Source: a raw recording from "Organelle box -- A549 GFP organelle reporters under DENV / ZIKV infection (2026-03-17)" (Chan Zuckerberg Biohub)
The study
Live A549 human lung adenocarcinoma cells, each well carrying one GFP-tagged organelle marker, were imaged in 3D every 6 h on a spinning-disk confocal in two uninfected wells, a Dengue virus well and a Zika virus well. The collection allows organelle and cell appearance to be compared across conditions; this field was not chosen for what it shows.

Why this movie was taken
It is one of 8 Zika fields with this marker; 18 uninfected and 9 Dengue fields share its layout and contrast. Left: GFP-tagged NPM1, a nucleolus marker, as a maximum projection that may not span the full cell depth (gamma 0.7; brightest parts can saturate). Right: label-free phase, one plane, reconstructed from brightfield. There are 5 frames, at 0, 6, 12, 18 and 24 h after the first; 0.353 µm per pixel. Filming began a few hours after virus was added; exact delay and dose are not given. No channel reports which cells are infected. Cells can move, divide or detach unseen between frames. Bleaching, drift and focus are uncorrected. Fields of one well may overlap and are not independent replicates.

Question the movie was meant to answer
Do the NPM1 signal, the nuclei or the cells' number and shape change over 24 h in the Zika well, and how does any change compare with the uninfected and Dengue wells?

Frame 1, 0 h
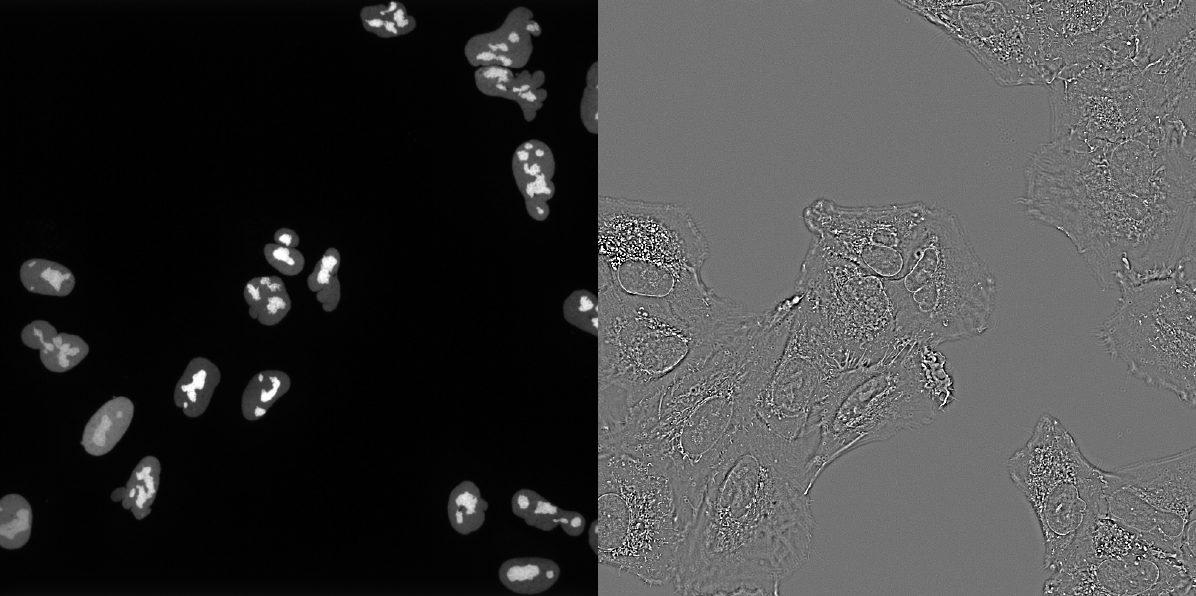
These A549 cells build ribosomes in their nucleoli, and tagged NPM1 reports the outer, granular compartment where pre-ribosomal particles mature. NPM1 is known to exchange between this liquid-like condensate and the nucleoplasm, and nucleolar stress can round the nucleoli or release NPM1 from them. Zika virus replicates on ER membranes in the cytoplasm, but in other work flavivirus capsid protein also reaches nucleoli, so the experiment asks whether infection disturbs NPM1, the nuclei or cell survival.

At this first time point, a few hours after virus was added, the nucleoli look assembled and probably active: about twenty nuclei concentrate NPM1 in one to several irregular, often branched bodies, above a weaker nucleoplasmic pool. The balance varies, with several cells in the left-hand island showing dimmer nucleoli and a relatively brighter nucleoplasm, which could reflect reporter expression, cell cycle or stress. Many nuclei are lobed or budded, and one cell appears to hold a small nucleus beside a larger one, perhaps from earlier faulty division. Whether this is the line's baseline requires the uninfected wells. The cells remain flat and spread in islands with open space, one ruffling at its free edge, and no rounded mitotic or dying cell is evident. Nothing here identifies infected cells.

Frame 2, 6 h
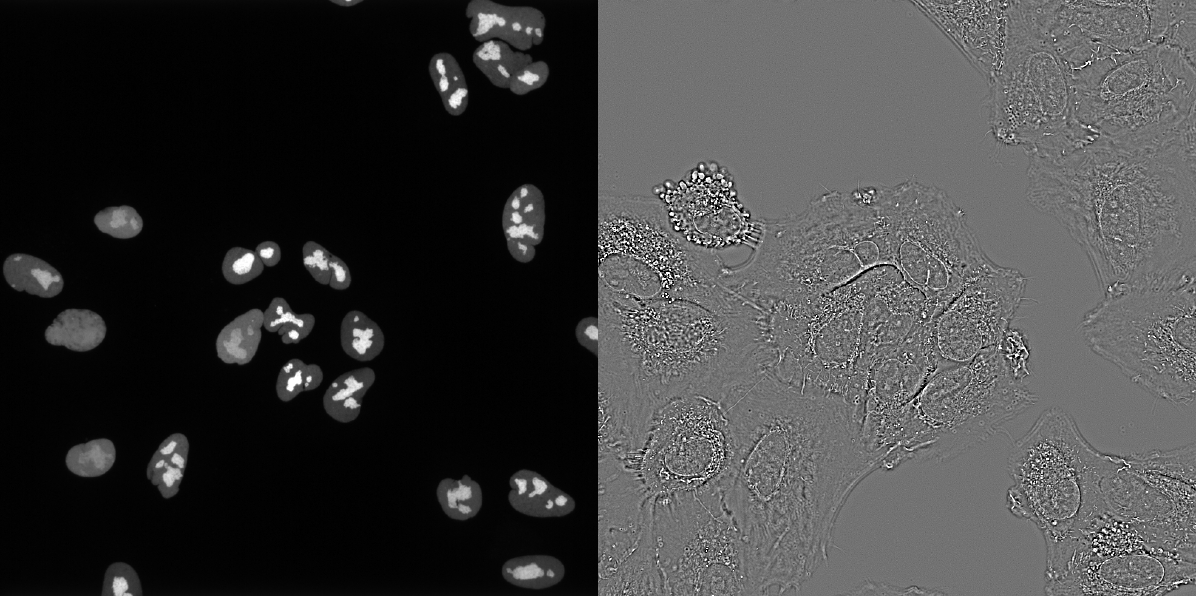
The nucleolar NPM1 pool is now weak or dispersed in a few cells of the left-hand island, while most of the field still looks assembled. One nucleus there holds NPM1 almost evenly, mottled with small dark patches and with no distinct nucleolus. It could be entering mitosis, when nucleoli normally dissolve and condensing chromosomes would exclude NPM1, or it could be releasing NPM1 under stress. A lower neighbour keeps only faint nucleoli, and its cell body looks contracted and granular around the nucleus.

At the island's edge, another low-contrast cell has rounded up and is blebbing, with thin fibres still tethering it. Its nucleus is unfragmented, so early death, infection-linked injury or incomplete respreading after division all remain possible.

Elsewhere the nucleoli stay bright and branched, so there is no field-wide nucleolar collapse. The central cells have rearranged and crowded together; migration or unseen division could explain this. A small nucleus still sits beside a larger one, suggesting a lasting abnormality.

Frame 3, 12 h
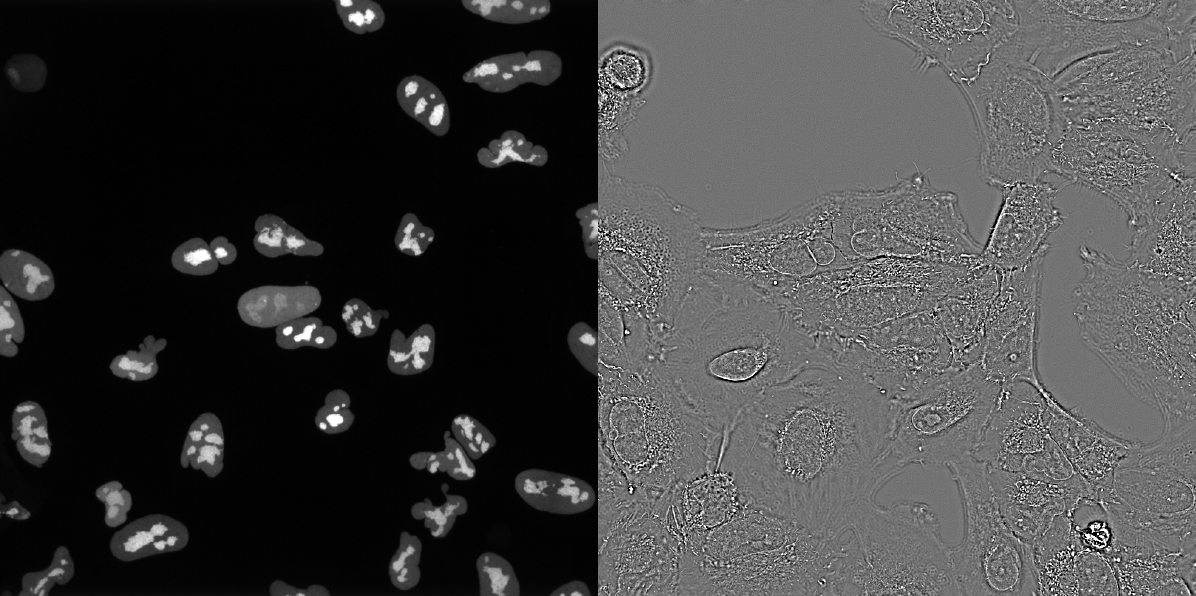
The population is still growing or moving in, and most cells keep assembled, probably working nucleoli. Roughly 33 nuclei now occupy the field, against about 22 at 6 h, and spread cells fill much of the lower gap. Division is plausible, but six-hour gaps hide how much is migration.

The evenly dispersed NPM1 seen at 6 h is gone: the two nuclei now about 25 µm to either side of that site both have well-defined nucleoli, one of them with a cluster of buds. If either is the same cell, or they are its daughters, NPM1 dispersal was reversible, favouring mitosis or recovery over lasting collapse. A central nucleus, probably a dim one seen before, is larger and still has faint nucleoli in a strong nucleoplasmic pool.

The blebbing cell has left its site, fate unknown. Near the upper left edge a smooth, rounded cell has weak NPM1 spread through its whole body, which fits mitosis best, though a detaching or dying cell is possible. A compact refractile body in the lower right island may be a dying cell.

Nuclear outlines are becoming more irregular, and one upper right nucleus curves over a dense granular mass in its cytoplasm, as if organelles gathered there were pressing on it. The large-small nuclear pair persists; none of this yet separates Zika from baseline.

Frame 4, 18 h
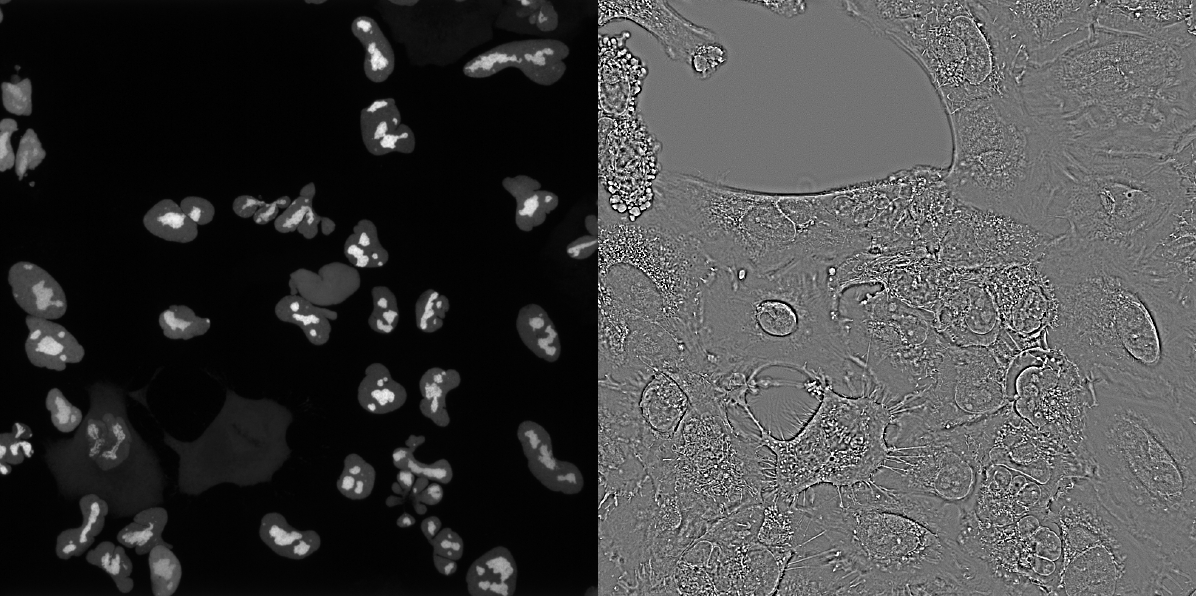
Several cells are now in or near mitosis, because NPM1 has spread into their cytoplasm. One is almost certainly dividing: NPM1 fills its whole body around a dark bar that fits a metaphase plate, and retraction fibres fringe its edge. A nearby nucleus with well-formed nucleoli at 12 h is gone, so it probably entered mitosis here. Its left neighbour also has cytoplasmic NPM1, but keeps a nucleus with ragged, dim nucleoli; it could be losing its envelope at mitotic entry, re-importing NPM1 after division, or leaking. At the top, a flat cell is diffusely filled with no distinct nucleus, and its neighbour and a cell at the right edge hold cytoplasmic NPM1 around nuclei.

The dim central nucleus behaves differently. It has become kidney-shaped and uniform, its faint nucleoli lost without visible chromosome outlines, and its NPM1 level has fallen by about half to near that of its neighbours' nucleoplasm. This favours continuing nucleolar disassembly, with NPM1 lost from the nucleus, over recovery, though very early mitosis is possible. Zika replication compartments dent nuclei in other work (PMC8699624), but its infection status is unknown.

In the lower right island, one nucleus or a cluster is split into many lobes and satellites, several retaining nucleoli, so faulty division is likelier than apoptosis. At the upper left edge, cells are densely blebbed over small angular nuclei with a few fragments, so they may be dying, though blebbing alone can be reversible. Most other nucleoli remain assembled, and nuclei number just under forty.

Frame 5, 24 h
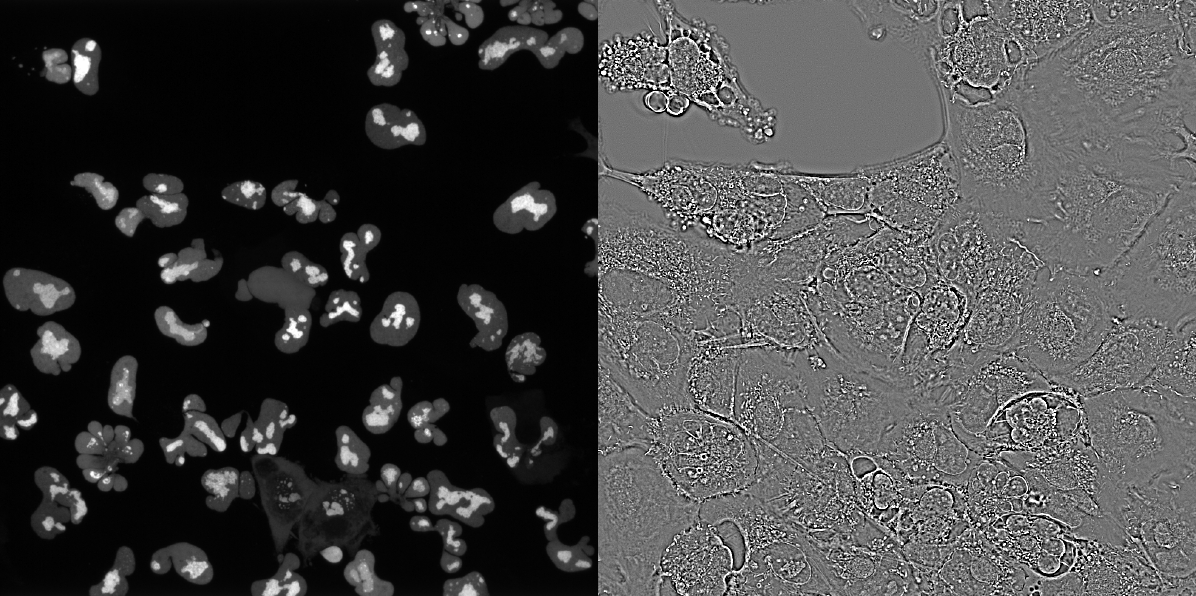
Many nuclei are now bent around something in the cytoplasm. At the upper right, left of centre and lower right, crescent-shaped nuclei cup compact, granular masses, and in one right-hand cell two nuclear lobes with nucleoli flank a zone that excludes cytoplasmic NPM1. In other work Zika gathers ER into a compartment beside the nucleus and makes the nucleus concave (PMC8699624). That is a good candidate here, but no viral or ER marker confirms it. Several cells also show large clear spaces; one displaces NPM1 and so is probably a vacuole, while others could be gaps between cells.

Two adjoining cells in the lower centre appear to be rebuilding nucleoli after a recent division: NPM1 still fills their cytoplasm, while their nuclei hold larger bodies among small foci, consistent with prenucleolar bodies. They are probably not daughters of the 18 h metaphase cell; two lobed nuclei with mature nucleoli near its old site fit that role better. Its left neighbour has apparently become a flower-shaped nucleus with cleared cytoplasm, and similar lobed clusters lie at the top where NPM1 was diffuse, favouring mitosis with poor chromosome segregation.

The central dim nucleus remains uniform and without nucleoli at an unchanged NPM1 level, which argues against very early mitosis and for persistent nucleolar loss of unknown cause. The upper left blebbed group shows fewer nuclei, one with fragments beside it, consistent with apoptosis; its neighbour has well-formed nucleoli.

Nuclei now number about fifty, and most nucleoli remain assembled, so division and arrival outweigh visible loss.

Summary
These A549 cells concentrate NPM1 in the nucleolar granular compartment, where ribosomal particles mature, and exchange it with the nucleoplasm. At 0 h most of about twenty nuclei held assembled, branched nucleoli, though several left-island cells already had a weaker contrast between nucleolus and nucleoplasm. At 6 h one nucleus had dispersed NPM1 almost evenly and a cell at the island's edge was blebbing. By 12 h about 33 nuclei occupied the field and that evenly dispersed pattern was gone, so it may have been mitotic or reversible.

At 18 h NPM1 had spread into the cytoplasm of at least five cells, one with a probable metaphase plate. The dim central nucleus had lost its nucleoli and about half its NPM1 level, and stayed uniform at 24 h. Upper-left cells blebbed densely at 18 h, and a nucleus there had fragments beside it at 24 h, suggesting death of at least one. By 24 h nuclei numbered about fifty; many were lobed, flower-shaped or curved around granular cytoplasmic masses. Two lower cells were probably rebuilding nucleoli.

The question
Partly. Within this field, cell coverage and nuclear number rise, and most nucleoli remain assembled; NPM1 changes are confined to individual cells. The clearest change is nuclear shape. By one outline measure, indented or lobed nuclei rise from under a tenth of whole, isolated nuclei at 0 h to about 70% at 24 h, and from 17% to about half in a second Zika field. In three uninfected fields from two wells they are 5–30% at 24 h, and about a quarter in one Dengue field. One uninfected field is nearly as crowded, so crowding alone is an unlikely cause. The other changes separate less well: nucleolar contrast stays near fivefold in these fields, nuclei multiply 1.6- to 3.1-fold in all of them, and dim nuclei, blebbing cells and cytoplasmic NPM1 also occur without virus. The shape change therefore fits a Zika effect but does not prove one: there is one Zika well, infected cells are unmarked, and only six fields were compared. It needs blinded scoring of all fields, with the well as the replicate.

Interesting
1. Crescent nuclei cup granular, organelle-rich masses at 24 h. In other work the Zika compartment beside the nucleus forms over 24 h and makes the nucleus concave (PMC8699624). Confidence is high for the shape, moderate for this cause. Test with double-stranded RNA, envelope and ER staining, matched cell by cell to nuclear outline.

2. NPM1 spread may precede flower-shaped nuclei. The left-hand cell with cytoplasmic NPM1 at 18 h is replaced at its site by a flower-shaped nucleus at 24 h; a diffuse upper cell is likewise followed by a lobed cluster. This could be failed segregation or mitotic slippage; Zika raises mitotic errors in neural progenitors (PMC5180086). Confidence is moderate. Test with histone and lamin reporters at five-minute intervals, varying light dose and infection.

3. The central nucleus dims and loses its nucleoli by 18 h, then stays uniform through 24 h. Impaired rRNA synthesis or NPM1 retention could explain this. Confidence is high that the pattern lasts, moderate that it is one cell throughout, and low for infection. Test with viral RNA or envelope staining, EU labelling of nascent RNA, and fibrillarin and UBF staining.

4. A small nucleus beside a larger one holds its own NPM1 body from 0 to at least 18 h, suggesting that it imports protein and perhaps carries active rDNA. Confidence is moderate; it might be a connected lobe. Test with 3D lamin imaging, rDNA FISH and EU labelling.

